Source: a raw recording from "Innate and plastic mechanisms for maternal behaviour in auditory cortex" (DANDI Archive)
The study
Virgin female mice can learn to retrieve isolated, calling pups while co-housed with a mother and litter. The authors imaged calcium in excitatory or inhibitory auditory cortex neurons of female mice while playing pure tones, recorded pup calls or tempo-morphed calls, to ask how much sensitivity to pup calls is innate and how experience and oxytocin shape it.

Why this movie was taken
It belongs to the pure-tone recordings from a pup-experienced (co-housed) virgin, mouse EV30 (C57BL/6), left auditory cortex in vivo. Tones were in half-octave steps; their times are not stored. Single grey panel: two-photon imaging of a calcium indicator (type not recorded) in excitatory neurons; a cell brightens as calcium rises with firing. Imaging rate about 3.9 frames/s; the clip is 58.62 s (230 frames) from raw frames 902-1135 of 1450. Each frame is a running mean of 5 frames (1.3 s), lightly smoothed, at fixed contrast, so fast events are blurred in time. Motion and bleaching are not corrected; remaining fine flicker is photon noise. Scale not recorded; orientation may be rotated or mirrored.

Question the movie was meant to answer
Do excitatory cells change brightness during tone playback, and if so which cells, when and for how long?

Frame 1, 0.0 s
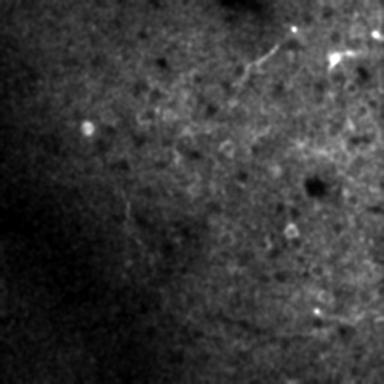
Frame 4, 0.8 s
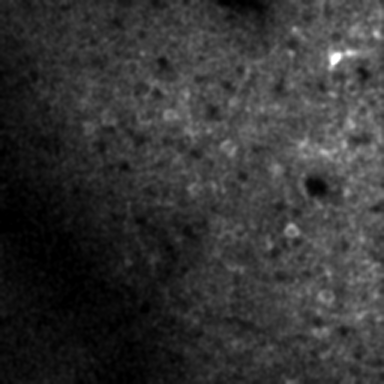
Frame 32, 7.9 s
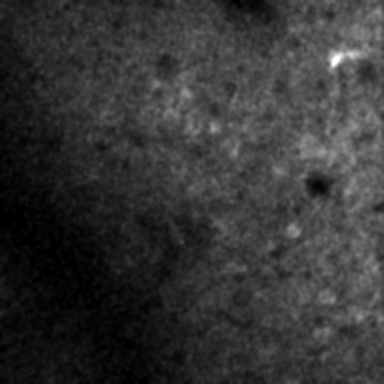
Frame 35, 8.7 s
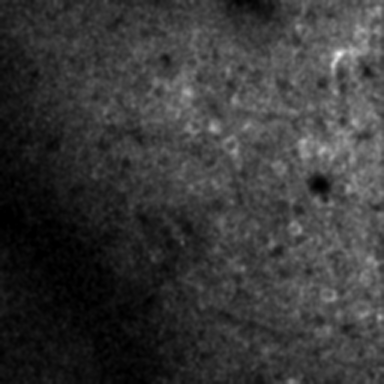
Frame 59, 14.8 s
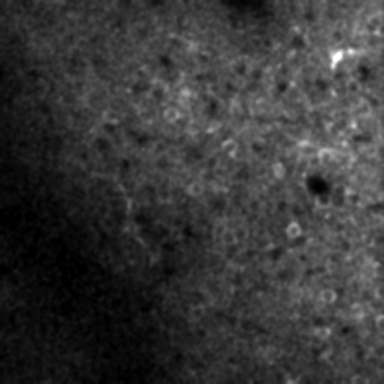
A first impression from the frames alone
One dendrite-like process appears repeatedly on the putative 5.1 s sound beat, including a beat with no somatic flash. Seen: the process is clear at 14.8 s and gone by 15.9 s, shows again near 20.0 s, and returns with the same bends at 40.2-41.0 s. A faint trace lies at the same place at 0.0 s and possibly near 25 s. Inference: these times are close to multiples of about 5.1 s (0, 15.3, 20.4, 25.5, 40.8), the period proposed for the neuropil. The notes explained the 15 s appearance by depth shift, but the rhythm across appearances was not considered. A dendrite driven on several successive sounds without a visible soma would suggest local synaptic or dendritic calcium, which somatic analysis would miss. A brief sound-triggered depth shift exposing the same labelled neurite remains a serious alternative.

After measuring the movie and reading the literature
A dendrite flashes on a possible shared rhythm
A thin nerve-cell branch, always faintly visible in this mouse's auditory cortex, brightened strongly for about a second twice in a minute, 100 frames apart on a possible 5.1-second rhythm; it is most likely part of an active neuron whose cell body was not identified in the image, and whether sound drove it is untested.

What could not be tested comes first: there are no sound times, only 230 of 1450 averaged frames, and one optical plane. So sound as the cause, and the absence of a flashing cell body, are both untested. 

What is seen is a thin, bent neurite in dim tissue that lights up and goes dark. On the proposed 12 beats it flashed strongly on 2 (frames 60 and 160), weakly on 2 (the clip edge and about 20 s) and not clearly on 8; the 11 off-beat windows were quiet. Both strong events have the same shape, with all visible segments rising together. The appearance near 20 s has a different shape and coincides with a change in tissue texture; that near 25 s is marginal.

A depth shift uncovering a steadily bright process is unlikely for the two strong events. The neurite is faintly visible at rest in this movie and in a second recording of the same field. After frame 59 the image stays put while it fades. A model from tissue texture and image shift tracks features that do depend on position, but misses both flashes. In the pup-call movie it flashed twice more, once with no image shift. The likely reading is calcium in a process that is always in the plane.

The rhythm is suggestive. Twenty frames (5.12 s) is the neurite's best period, but corrected for searching periods p is only 0.03, or 0.055 without the clip edge. Two other cells peak near the same grid. Against this, whole-field brightness (p=0.21) and population onsets are not significant, two other tone movies lack the period, and the process is faintly visible off the beat at frames 206-209. Tone-evoked twitches could give the same locking. 

'No somatic flash' holds for the round neuron, which was silent at frame 60, but not for the field as a whole: a weak spot near (43,191) follows the neurite slightly better than chance. Its identity is unknown. A parent soma is usually outside a single plane anyway, and published branches mostly act together, so a local dendritic event is not supported.

The frame averaging blurs timing but cannot make the shape or the period; the excerpt does limit the count. The nearest known result, tone-evoked dendritic calcium in auditory cortex (PMC9233502), leaves only another example here. The source paper could not be opened; its record mentions no dendrites. This is an ordinary active neurite with an unproven link to the sounds.

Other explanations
1) Depth shift exposing a steady neurite (about 8% for frames 60 and 160; even odds for 77-81). For: lateral motion just before frame 59 and at about 160-163; texture similarity dips near 79 and 160; frames 1-3 are among the best texture matches to frame 160 and also show the process. Against: visible at rest, fades without motion, texture model fails to predict it, still-image repeat at frame 117 of the pup-call movie.
2) Spontaneous or arousal events falling on the grid by chance (about 35-40%). For: two strong events; scan p 0.03-0.055; population onset test p=0.16, scan p=0.96; field scan p=0.21; no period in two other tone movies; off-beat frames 206-209. Against: off-beat windows quiet, two other cells near the same grid. Sound-evoked twitches could produce locking without hearing by this neuron.
3) Branch-local calcium (about 15%). For: no clear soma shares the events. Against: one optical section usually misses the soma; all visible segments rise together; and a weak co-active spot does exist at (43,191), r=0.58 versus a shifted-trace 95th percentile of 0.54, 3.2 and 2.3 sd at the two events. Whether it is a soma, another neurite or an unrelated co-driven cell is unknown.
4) The round neuron as parent: disfavoured; silent at frame 60, active at 180 when the process is not, though both are active at frames 1 and 160.
5) Axon: not excluded.

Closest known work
Nearest: PMC9233502 (opened): tone-evoked two-photon calcium in tuft and basal dendrites of layer 2/3 auditory cortex neurons, branches usually alike, events occasionally in one branch. It differs in having known sound times, anaesthesia, fear learning and somata traced. What is left as new here: only one more example, in a pup-experienced virgin, without sound times.
PMC6974354 (opened): visual cortex layer 5, branch-specific events under 3%; different area and cell type.
PMC6664352 (opened): review; apparent branch-specific signals may be global if the trunk is unseen.
PMC13326863 (opened): pure tones trigger whisker twitches during auditory cortex imaging; the movement rival.
PMC7318612 (abstract only): z-motion artefacts in imaging.
PMC8387235, PMC13321355 (opened): maternal behaviour; passages read show no dendrite imaging.

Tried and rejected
NEEDED BUT IMPOSSIBLE: folding all 1450 raw frames, matching to the stimulus log, a z-stack to find the soma, animal-movement records. None is available.
CAME OUT AGAINST THE CLOCK: population onset test p=0.16 (10 bouts), period scan p=0.96; field scan p=0.21; no 20-frame period in 3 other movies; process locking without its two strong events p=0.076, on ranks p=0.035. The 5.1 s period was proposed from this same clip, so fixed-period p values (0.003 to 0.03) are optimistic.
CAME OUT AGAINST 'NO SOMA': spot at (43,191) above the shifted-trace null.
REJECTED: depth exposure as the cause of the two strong events; the round neuron as parent.
PROCESSING: the 5-frame mean blurs events and can lengthen them but cannot create a bent, repeated shape or a 20-frame period; the 230-frame excerpt leaves few cycles and cuts the first event. One-plane imaging is what hides the soma. Inversion of the running mean is approximate, so duration and decay are not claimed. Image speed folded at 20 frames has no clear peak.

